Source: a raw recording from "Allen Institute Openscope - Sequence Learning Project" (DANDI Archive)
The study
Head-fixed mice on a running wheel passively watched three 2 s greyscale natural movie clips (A, B, C) during two-photon imaging of four visual cortical areas. Random-order sessions came before and after training on the fixed sequence A-B-C. The study asks whether cortical neurons come to predict a learned sequence, and whether this is common to several areas.

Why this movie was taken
It is one recording of many, not chosen for what it shows. Awake male mouse 680787 (103 days, Cux2-CreERT2;Camk2a-tTA;Ai93, GCaMP6f in upper-layer excitatory neurons, brighter when a cell fires) had 3 earlier training sessions. Anteromedial visual cortex (AM), 169 µm deep, 32 min into a random-order session. Left: fluorescence, fixed contrast. Right: dF/F against each pixel's median in this clip, 0% black to +23% white; steady activity may be hidden and dim pixels are damped. Flickering speckle is noise. 142 frames over 59.26 s (about 0.42 s each, 4 raw frames averaged), smoothed and shrunk; 1.21 µm per pixel. Onsets (s): B 0.8, 6.8, 30.8, 44.9, 50.9, 54.9, 58.9; A 4.8, 24.8, 26.8, 36.9, 46.9, 56.9; C -1.2, 8.8, 12.8, 14.8, 38.9, 40.9, 48.9; grey otherwise. Recorded running speed is 0 throughout.

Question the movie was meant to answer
Which cells, if any, change in brightness, when, and is there any relation to the clips or grey screen?

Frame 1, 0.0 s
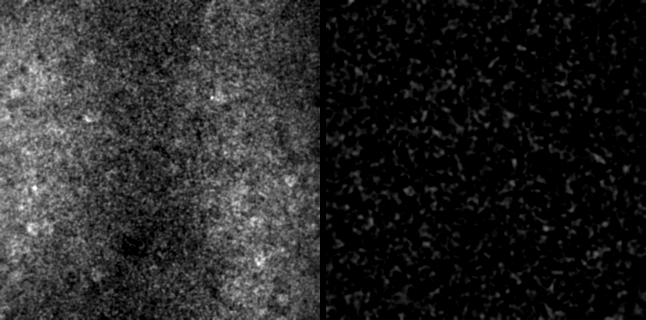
These are upper-layer excitatory neurons in anteromedial visual cortex, a higher visual area that receives input from primary visual cortex and exchanges signals with association regions. When such a neuron fires, calcium enters through voltage-gated channels and binds GCaMP6f, so its cell body brightens within a fraction of a second and fades over roughly a second or less as calcium is pumped out. With four raw frames averaged, brief bursts should appear as one- to few-frame flashes, and single spikes may be missed. In other work, layer 2/3 firing is sparse, and each cell prefers particular image features, so a clip should recruit only a few cells. The random clip order, separated by unequal grey periods, tests whether responses follow a clip's content, its onset or its absence; learned prediction would need comparison across sessions.

Clip C is now in its last 0.8 s, and the mouse is stationary. A handful of compact somata stand out above diffuse neuropil, probably from higher resting calcium or indicator level. The dimmer band between the brighter flanks is probably shadowed by an overlying vessel, so activity there would be harder to detect. The dF/F view contains only scattered speckle, with no convincing cell-sized transient, so the population appears near baseline.

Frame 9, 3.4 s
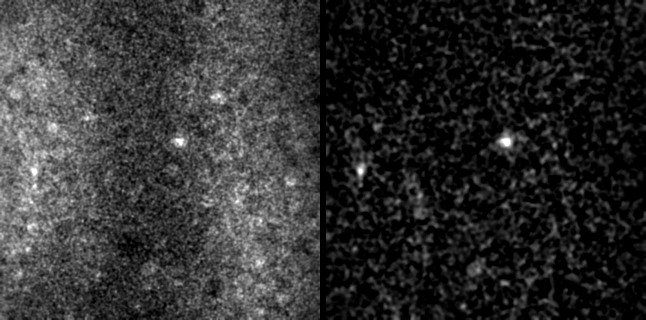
One neuron at the edge of the shadowed band fires strongly near the end of clip B. Its soma is weakly and intermittently above baseline from 0.8 to 2.1 s, then jumps to about 30% above its surroundings at 2.5 s, 1.7 s into B. In that frame its dendrites light up too, a thick branch running obliquely away and a thin one continuing beyond the far side of the band, probably filled by back-propagating spikes. They have faded by 2.9 s while the soma stays bright, which suggests a few spikes followed by a burst. With 0.42 s averaging I cannot say whether the burst precedes or meets B's end at 2.8 s, so late images, the screen change and spontaneous firing remain possible.

A second neuron, in the nearer flank, bursts in the same frame and has nearly cleared by 2.9 s. A smaller source in the flank across the band lights up only at 3.4 s, 0.6 s into grey. Background dF/F also rises at 2.9 and 3.4 s, about equally in the band and the flanks, so shared neuropil activity and stray screen light cannot be separated. Most somata remain quiet.

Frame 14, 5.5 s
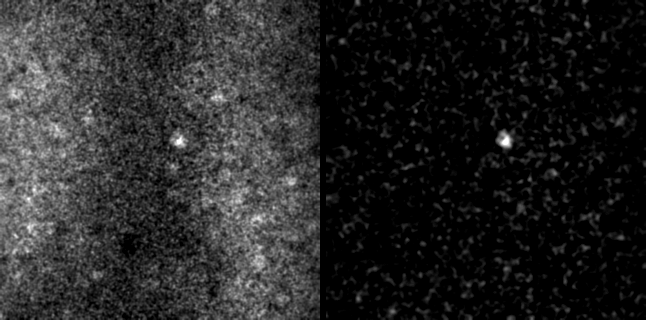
The neuron at the edge of the shadowed band keeps firing through the grey period rather than producing one burst at B's end. A single brief GCaMP6f transient should fade within about a second, yet this soma stays 23-26% above its surroundings from 3.4 s and swells to about 32% at 4.6 s, which implies new spikes. In that frame the same branches that lit up at 2.5 s light up again, the oblique one and the thin one beyond the shadowed band, and both are dark again by 5.0 s. Because the same branches return with each surge of the soma, they are very probably its own dendrites, filled by back-propagating spikes and clearing faster than the soma because they are thin.

The second burst falls close to A's onset at 4.8 s, and with 0.42 s averaging I cannot say which came first. Activity outlasting B by two seconds weakens a simple response to its last images and favours a spontaneous or internally sustained bout. By 5.5 s, 0.7 s into A, the soma is fading and no other cell has clearly joined. The second flank source is fading at 3.8 s and gone by 4.2 s, as one brief transient allows.

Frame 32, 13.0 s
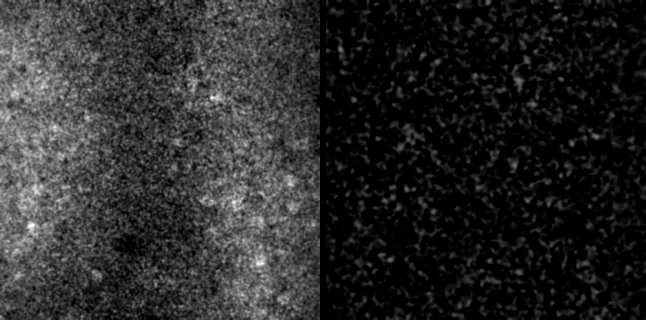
The persistently active neuron winds down, and a flank neuron fires a strong isolated burst during clip C. The first soma falls from 5.5 s, with a brief recovery at 6.3 s, is faint at 8.0 s and lost in the noise by 9.2 s. That tail is longer than one GCaMP6f transient should leave, so the cell probably kept firing at a falling rate through A and into B. The second neuron, which also burst at 2.5 s, saturates dF/F at 10.1 s, 1.3 s into C, and is nearly gone at 10.5 s. Its earlier burst fell late in B, so it is not tied to one clip.

By chance the clips ran in the trained order, A-B-C, from 4.8 to 10.8 s. B's return did not re-excite the first neuron, nor did its end at 8.8 s, which weakens a reliable B response, although recent firing may have left the cell less excitable.

Smaller sources brighten late in A (6.7 s), early in C (9.2 s) and, as an adjacent pair beside the band, 1.8 s into grey (12.6 s). A cluster at the field's margin is active at 8.4-8.8 s and again at 12.2 s, so it too fires in clip and grey alike.

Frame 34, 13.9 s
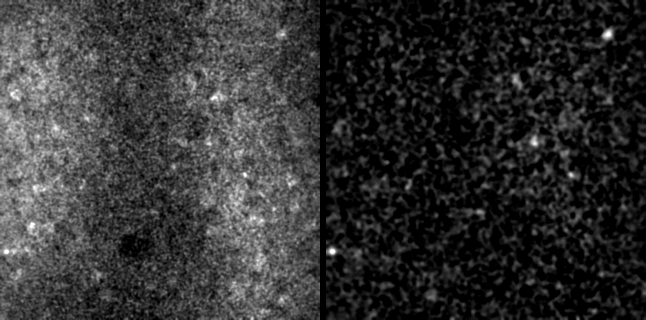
Several small sources become active together about a second into clip C, ending a quiet spell. One in the flank beyond the shadowed band is already faint at 13.4 s and clearer at 13.9 s. Three others, including the two strongest near opposite margins of the field, stand out only at 13.9 s. A weaker spot over a ring-shaped soma beside the band, where the nucleus probably excludes GCaMP6f, has been on since 12.6 s, before C began, and lasts to 13.9 s. It is therefore probably firing at a low rate on its own and not answering the clip.

A response to C's onset at 12.8 s should have begun by 13.4 s, so the later sources fit better with an image feature inside the clip, or with a shared spontaneous event. The source at the field's edge is very compact and may be a dendrite rather than a soma. Background dF/F rises across the field in the same frame, which fits a burst of shared neuropil input; the tissue shows no measurable sideways displacement, so movement need not be invoked. C restarts at 14.8 s, and content-driven cells should fire again near 15.9 s.

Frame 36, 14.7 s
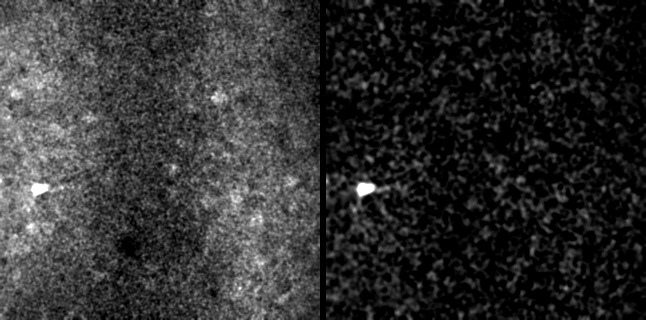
One neuron in the flank fires a strong burst at the end of clip C. Its soma is already modestly active at 14.3 s, about 10% above its surroundings, then saturates both views at 14.7 s, a steep rise that implies several closely spaced spikes. The tapered body and the process running toward the shadowed band, with a fainter one on another side, look like a pyramidal cell whose proximal dendrites fill with calcium, probably from back-propagating spikes. Other bright somata are unchanged, so a focus shift is an unlikely cause.

The burst comes about 1.9 s after C's onset, so late images in C could drive it, but it could also be spontaneous. C's restart at 14.8 s is too close to exclude overlap within this frame; a content-driven cell should fire again near 16.7 s.

The small sources active at 13.9 s have mostly faded by 14.3 s, the strongest to about half, as expected if each fired only a brief burst.

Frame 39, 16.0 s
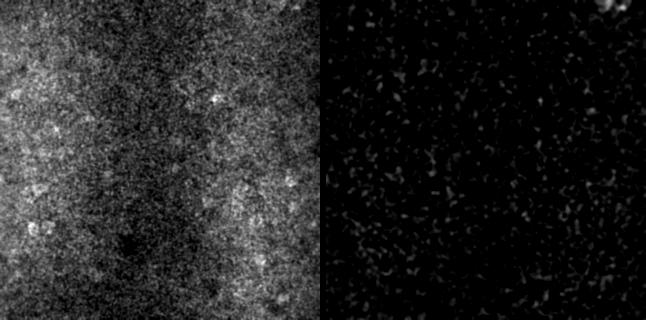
The flank neuron's burst is over within a second: its soma saturates at 14.7 s, is down to roughly a third at 15.1 s and back at baseline by 15.6 s. That is fast but believable for GCaMP6f; in slice recordings from other neurons its dendritic signal after five spikes halves in roughly 0.3 s (PMC5138832), so one averaged frame can remove most of a brief transient. The tissue shows no measurable sideways displacement in these frames, so a short burst with no further spikes is the simplest reading.

C restarts at 14.8 s without a clear onset response at 15.1 or 15.6 s. At 16.0 s, 1.2 s into C, the margin cluster that was active at 8.4 and 12.2 s brightens again, while background dF/F falls to one of its lowest levels so far. The ring-shaped somata stand out more because the neuropil around them has dimmed, suggesting a lull in shared input. The other sources active at the matching moment of the previous C do not clearly return, which weakens a content-driven response. The flank neuron's own test, near 16.7 s, is still to come.

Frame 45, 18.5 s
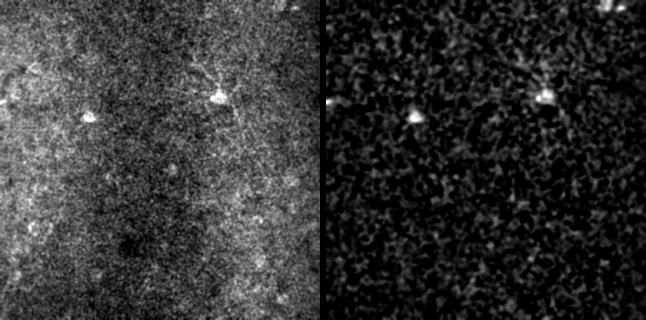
At least two neurons on opposite sides of the shadowed band brighten together during grey, 1.7 s after clip C ended at 16.8 s. One is only just above baseline at 18.1 s and the other at baseline; both are strong at 18.5 s, which fits near-coincident bursts, as in a spontaneous cortical event. It is late for a simple offset response. The already bright soma beside the band also reveals several branching processes, probably its dendrites filled by back-propagating spikes.

Background dF/F roughly doubles in the same frame and the margin cluster returns, so input to the whole area probably rose with no change on the screen. Sideways displacement is too small to measure, which makes movement a weak alternative, though a small change of depth cannot be excluded. A separate soma near a corner flashes at 18.1 s and is almost gone by 18.5 s, as a brief burst allows.

The margin cluster had stayed active from 16.0 to 16.8 s, through C's end. The flank neuron did not repeat its burst near 16.7 s, where only a weak spot appeared beside the band, weakening a late-C response.

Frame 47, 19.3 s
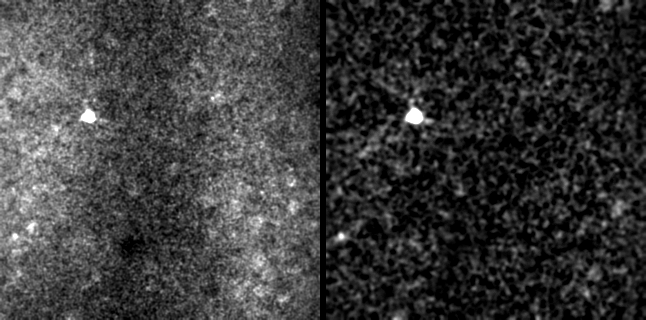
One neuron at the edge of the shadowed band keeps firing and builds up calcium during grey, while its partner across the band decays after a single burst. The first soma grows in each successive frame from 18.5 s and its core saturates both views by 19.3 s, with short stubs of process now visible, probably proximal dendrites. GCaMP6f would already be decaying after a single burst, so the build-up implies continued spiking. At 2.5 s into grey and with no clip until 24.8 s, this is probably spontaneous or internally sustained activity.

The partner falls from 13% to 11% and then 5% above its surroundings between 18.5 and 19.3 s, an ordinary GCaMP6f tail, which supports the paired burst proposed at 18.5 s. Background dF/F climbs to its highest so far at 19.3 s, more in the flanks than in the band. With the screen constant, this is probably shared neuropil activity. A compact source near a corner of the far flank flashes at 18.9 s, and a small source in the first neuron's flank appears at 19.3 s and needs confirmation.

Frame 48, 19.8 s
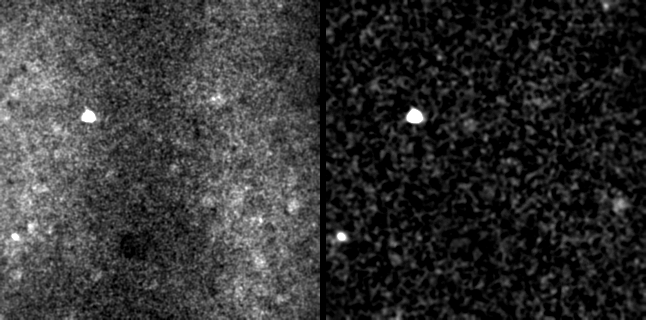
A second source now joins the persistently active neuron during grey, 3.0 s after clip C ended. The small source in the same flank, which I said needed confirmation, is brighter and larger at 19.8 s, in the same place, while background dF/F falls. A rise against a falling background favours real calcium entry over a general brightening, although local movement is still possible. It is compact enough to be the edge of a soma or a dendrite cut in cross-section.

The neuron beside the shadowed band keeps its soma saturated, but its short process stubs have almost vanished. Thin dendrites have more membrane for their volume and clear calcium faster, so its spiking may have slowed, although a slight focus change could also hide them. Saturation conceals whether somatic calcium is still rising or has begun to fall. With the screen unchanged since 16.8 s, both signals are probably spontaneous, and most of the population stays quiet.

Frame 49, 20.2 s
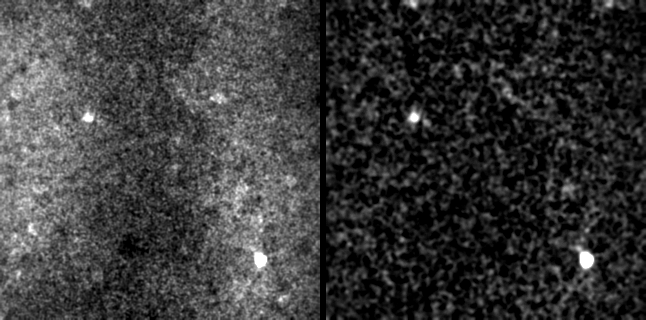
A neuron in the flank across the shadowed band fires a strong burst during grey, 3.4 s after clip C ended. Its dF/F is near baseline at 19.8 s and saturated at 20.2 s, with a short stub and faint beads leading away, probably a proximal dendrite filled by back-propagating spikes. This is the same cell that burst late in B at 2.5 s and in C at 10.1 s, so it fires in grey as well as during two different clips. With no screen change since 16.8 s, the burst is probably spontaneous.

The small source in the opposite flank drops to about a third in one frame, the usual pace after brief spiking in this recording. The neuron beside the band also weakens, its saturated core shrinking to about a quarter of its area, which fits slower spiking. Background dF/F rises again across the field to nearly its 19.3 s level, so shared input probably surges a second time. The shift from one neuron to the other could be an ordered handover or simply two cells sampled at different moments of the same wave.

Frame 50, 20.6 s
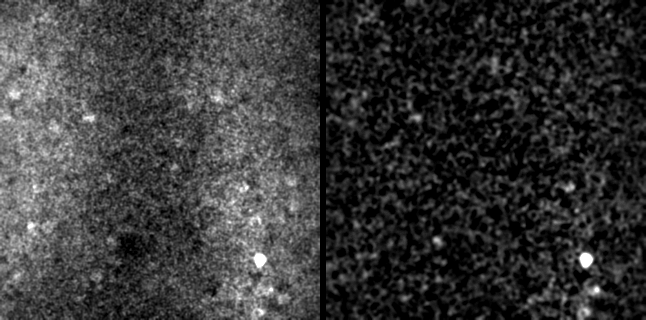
The neuron across the shadowed band is still full of calcium 3.8 s into grey, so its burst at 20.2 s was followed by more spikes. Its soma stays saturated in the same place, and a transient left to decay would already have lost much of its signal. Saturation hides whether firing is still rising. Its short dendritic stub has faded, as expected if thin processes clear calcium first.

The neuron beside the band has fallen to under half of its previous signal, leaving a small, flattened remnant where its soma was saturated at 19.8 s. That pace fits GCaMP6f after firing stops, so its bout of about two seconds is probably over.

Two compact sources near the active neuron also brighten, one of them at the field's edge, and a weak spot appears in the band. They could be neighbouring cells or cut dendrites sharing the same surge of input, since background dF/F remains high. With the screen unchanged, no clip-driven response is implied.

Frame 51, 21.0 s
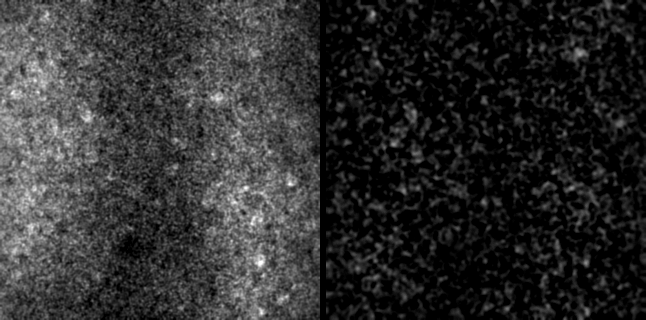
The neuron across the shadowed band stops firing, and the surge of activity in grey dies away 4.2 s after clip C ended. Its soma saturated dF/F at 20.2 and 20.6 s and falls to about 5% above its surroundings at 21.0 s. A loss of two-thirds or more in one averaged frame is typical of bursts in this recording, because GCaMP6f clears a short volley in a few tenths of a second, so the two-frame plateau still reads as a real burst. The modest spot left in the fluorescence view is probably resting indicator.

The two compact sources near it fade in the same frame, and the remnant beside the band shrinks further to about 6%. Background dF/F falls by nearly half at the same moment. Cells and neuropil declining together fit the end of a shared, internally generated episode that began near 18.5 s. The few diffuse patches elsewhere are too faint to count as firing. The population is approaching baseline, with no clip until A at 24.8 s.

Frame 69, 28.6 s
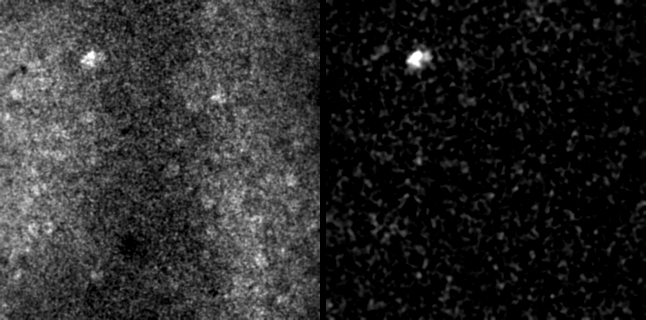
A neuron where the flank meets the shadowed band fires late in both consecutive showings of A. It is at baseline at 26.1 s, brightens to about 16% above its surroundings at 26.5 s, 1.7 s into the first A, is silent again at 26.9 s, and saturates dF/F at 28.6 s, 1.8 s into the second. The same soma at nearly the same clip time makes drive by A's late images plausible; near 38.7 s is the next test. The dimmer lobe beside its core at 28.6 s may be a proximal dendrite or a neighbouring cell.

Other cells fire once each. In the far flank one soma, also active at 3.4 s in grey, is bright from 25.6 to 26.5 s in the first A, joined briefly by another at 25.6 s, and one of two adjacent ring-shaped somata saturates at 26.5 s. None of these repeats at the matching time of the second A, when two different sources flash at 27.7 s. Strong bursts also occur in grey, in two cells together at 24.0 s. The first A therefore overlaps several cells firing one after another, but only the late-A neuron keeps its timing.

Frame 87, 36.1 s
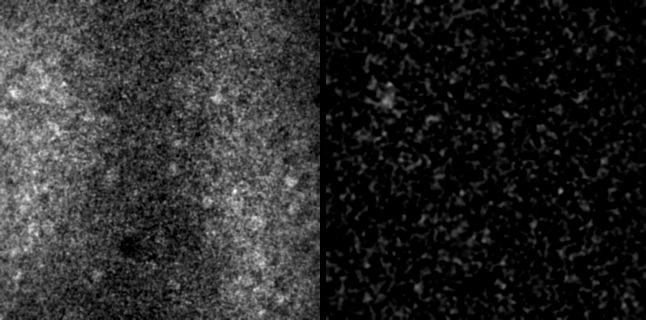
Several neurons become active together about 0.8 s after clip B gives way to grey, the clearest multi-cell event so far. All are near baseline at 32.4 s, late in B. By 33.6 s two somata in the flank across the shadowed band are saturated, though more than 300 µm apart, and weaker somata join on both sides. One of two adjacent ring-shaped somata brightens, the same one as at 26.5 s, while its neighbour does not, so firing is selective.

Most of them have nearly cleared by 34.0 s, as after one brief burst. The strongest cell instead stays bright for about 1.3 s, dimming at 34.0 s and recovering at 34.5 s, so it must have fired again before clearing between 34.9 and 35.3 s; its dark centre is probably the nucleus. Sources at two edges of the field also persist or reappear up to 34.9 s. By 36.1 s only a weak, diffuse patch remains elsewhere.

Activity also followed B's first end, but in different cells. An offset response, late-B drive and a spontaneous event remain possible; B's next end into grey, at 52.9 s, is a test. The late-A neuron had faded to near baseline by 29.0 s, as one burst could.

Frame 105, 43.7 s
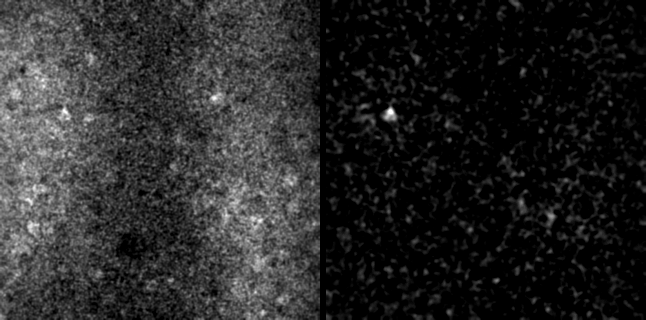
The late-A neuron fires again on time, and three of the cells that fired together at 33.6 s do so again. Its soma begins to brighten at 38.2 s and saturates at 38.7 s, 1.8 s into A, in the same place as at 26.5 and 28.6 s, which supports drive by A's late images. It is back at baseline by 39.5 s but brightens again at 39.9 s, 1.0 s into C. That second rise needs new spikes, so the cell is not exclusive to A.

At 40.8 s, at the end of the first C and just before it restarts, two somata in one flank and one nearer the band brighten together, then fade through 41.2 s. They are the same three cells as at 33.6 s, spread over 300 µm, but the ring-shaped soma stays silent. Since the first event came in grey and this one late in C, the grouping probably reflects shared connections or input rather than one image; recurring groups of this kind are known in visual cortex with and without stimuli (PMC8376248).

The repeatedly bursting flank neuron fires 0.5 s into A and again 1.4 s into C. A triangular, probably pyramidal soma is active at 43.7 s, 0.8 s into grey, with two weak sources across the band.

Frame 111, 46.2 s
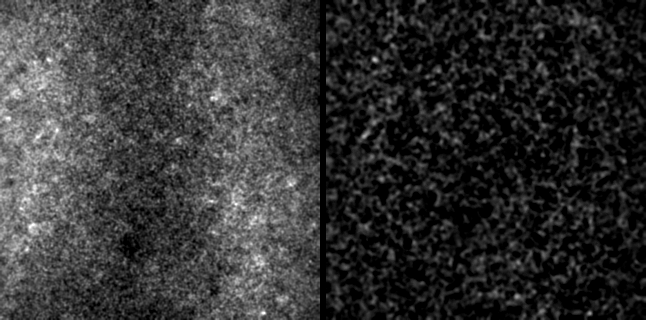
The population settles back toward baseline and B's onset at 44.9 s recruits no clear group of cells. The triangular neuron falls to about a quarter of its signal between 43.7 and 44.1 s, the usual pace for a brief burst in this recording, so real firing shortly after C ended remains the simplest reading. Whether it was a C-offset response cannot be told from one event.

In the flank across the shadowed band, one small source appears at 44.1 s, strengthens in place at 44.6 s and is gone by 45.0 s, while a weaker neighbour flickers from 43.7 to 45.0 s. That persistence makes low-rate spiking in grey plausible. A corner source peaks at 44.1 s with a weak remainder at 44.6 s, and a compact source in the opposite flank flashes only at 45.8 s, 0.9 s into B, a single-frame candidate.

Background dF/F climbs steadily during B, perhaps from shared neuropil input or stray screen light. The tiny spots and short streak at 46.2 s are more likely dendrites than somatic firing.

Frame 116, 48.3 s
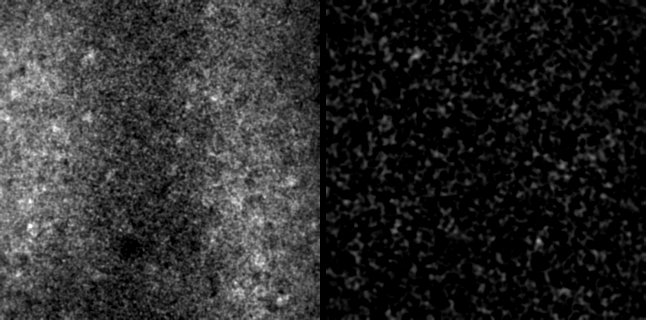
The bright resting neuron beside the shadowed band fires briefly late in B, 1.8 s after onset. Its soma brightens at 46.7 s together with a process leading away from it, probably a proximal dendrite filled by back-propagating spikes, while a diffuse patch rises in the opposite flank. By 47.1 s, just after A begins, the dF/F signal has gone, though the soma keeps its resting fluorescence. A loss within one frame is common here after small bursts, and this soma showed processes in the same way at 18.5 s in grey, so its firing is real but not tied to B.

A's onset recruits no group. A source cut by the field's edge is brightest at 47.1 s. A compact source in the far flank flashes at 47.9 s, 1.0 s into A, the same place and clip time as one at 27.7 s, a weak candidate for content drive.

At 48.3 s, 1.4 s into A, one of two weak spots lies exactly over the late-A neuron, about 10% above its surroundings. This is a faint early echo of its earlier bursts; the moment nearest 48.7 s is still to come.

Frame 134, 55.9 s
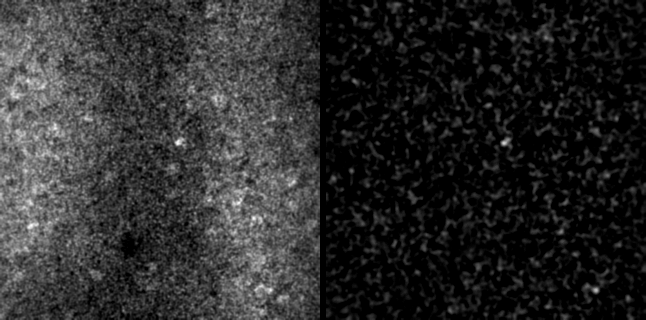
The neuron that opened the recording begins a second long bout at the edge of the shadowed band. It is silent at 48.3 s and saturated at 48.8 s, 1.9 s into A, and the same oblique and far-side dendrites that lit up at 2.5 and 4.6 s light up again, with a third branch. The soma dips at 49.6 s in C, recovers from 50.0 to 51.7 s as C gives way to B, and sinks almost to baseline at 52.5-53.0 s. It restarts in grey at 53.4-53.8 s, holds until 55.5 s and shrinks by 55.9 s. Repeated recoveries across A, C, B and grey mean repeated spiking, probably internally sustained and not locked to any clip.

The repeatedly bursting flank neuron saturates at 50.9 s, at the C-to-B change, and fires again at 51.7 s, so the weak signal at 52.1 s is the tail of the second burst. One cell of the recurring trio is weakly active at 50.9 s.

B's end at 52.9 s recruits no group, weakening the offset response. The late-A neuron fades to near baseline at 48.8 s, so this showing gave only a weak response at 48.3 s. A small flank source at 55.9 s is a single-frame candidate.

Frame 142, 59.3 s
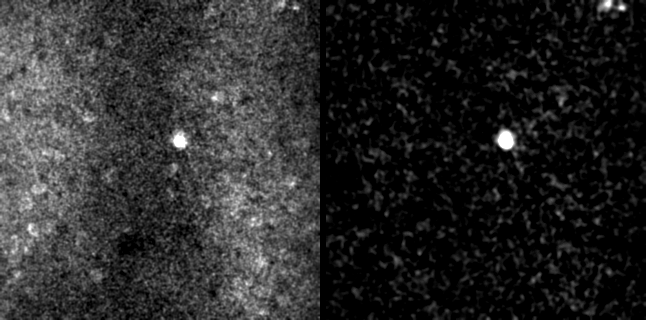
The neuron at the edge of the shadowed band ends its bout, then fires its most forceful burst. Its soma is at baseline at 57.2 s, faintly active at 58.0-58.4 s and saturated at 58.8 s, when several dendrites light up more brightly than in any earlier burst, one continuing beyond the shadowed band. The branches match those at 2.5, 4.6 and 48.8 s, so this is one cell throughout. They are probably filled by back-propagating spikes, perhaps with dendritic calcium spikes. By 59.3 s, 0.4 s into B, the soma remains saturated while they have nearly vanished, as faster calcium clearance in thin processes predicts.

The burst falls at the A-to-B change, but this cell also fires in grey, so clip drive is unproven. The late-A neuron, a different cell, stays at baseline at 58.4 and 58.8 s, so its late-A firing fails here.

One flank soma bursts very strongly 1.4 s into B and is nearly clear a frame later, as a single brief volley would be; a second source beside the band lasts two frames. The margin cluster returns at 58.8-59.3 s. Firing stays sparse, and no clip or grey onset reliably recruits a group.

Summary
Upper-layer excitatory neurons in AM combine visual, local recurrent and association input, and their spikes admit calcium that brightens GCaMP6f. Here the mouse was stationary and firing was sparse, with one or a few cells active at a time. One neuron at the shadowed band dominated: it fired from about 2.5 to 8.0 s, from 48.8 to 55.9 s and at 58.8-59.3 s, lighting the same dendrites at 2.5, 4.6, 48.8 and 58.8 s. In unchanged grey from 18.5 to 21.0 s, cells on both sides of the band fired while background fluorescence rose across the field, probably a spontaneous surge of shared input. A different neuron fired late in A at 26.5, 28.6 and 38.7 s. Three cells brightened together at 33.6 s and again at 40.8 s. Most brief bursts lost about three-quarters of their signal in one 0.42 s frame, the fast clearance expected of GCaMP6f. No sideways displacement was measurable, although small changes of depth cannot be excluded.

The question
Partly. Individual cells clearly change brightness, but most show no fixed relation to the clips. The best candidate is one neuron 1.7-1.8 s into A: strong in three of six showings (26.5, 28.6, 38.7 s), weak at 1.4 s in a fourth (48.3 s), and absent in two (near 6.5 and 58.6 s). It also fired 1.0 s into one C (39.9 s). This timing is unlikely by chance for that cell alone, but only marginal once all cells and clip moments searched are counted. Another flank neuron fired late in B, in C, in A and in grey (2.5, 10.1, 20.2, 37.4, 40.3, 50.9, 51.7, 56.7 s), so it is not selective. The late-C burst (14.7 s) did not recur at 16.7 s, and the three-cell group fired once in grey and once late in C. Background brightness did not differ between clips and grey. Trials are few, and learned prediction cannot be tested within one session.

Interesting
1. One neuron fired for seconds across clip and grey changes, and its four bursts that lit dendrites each came 1.7-1.9 s after the last screen change, close to the next one. Bouts could reflect recurrent input or changing excitability; the timing could be a response to the change, an effect of the regular 2 s rhythm, or chance, since its other surges are not so timed. I am confident of the bouts, not of the timing. Test: spike-inferred timing at full frame rate across the session.

2. The same dendrites lit in each strong burst and faded while the soma stayed bright. This suggests back-propagating spikes, perhaps with dendritic calcium spikes, and faster clearance in thin dendrites. I am fairly confident they belong to this cell. Test: fast multi-plane imaging with a calcium-independent marker.

3. Three cells up to 340 µm apart fired together at 33.6 and 40.8 s, in grey and late in C, without all their neighbours. Two joint events are rarer than shuffled timing predicts, but the group was picked after looking, so confidence is moderate. They may share input or connections, or follow arousal. Test: coactivity against shuffled data across the session, with pupil size and the other imaged areas.

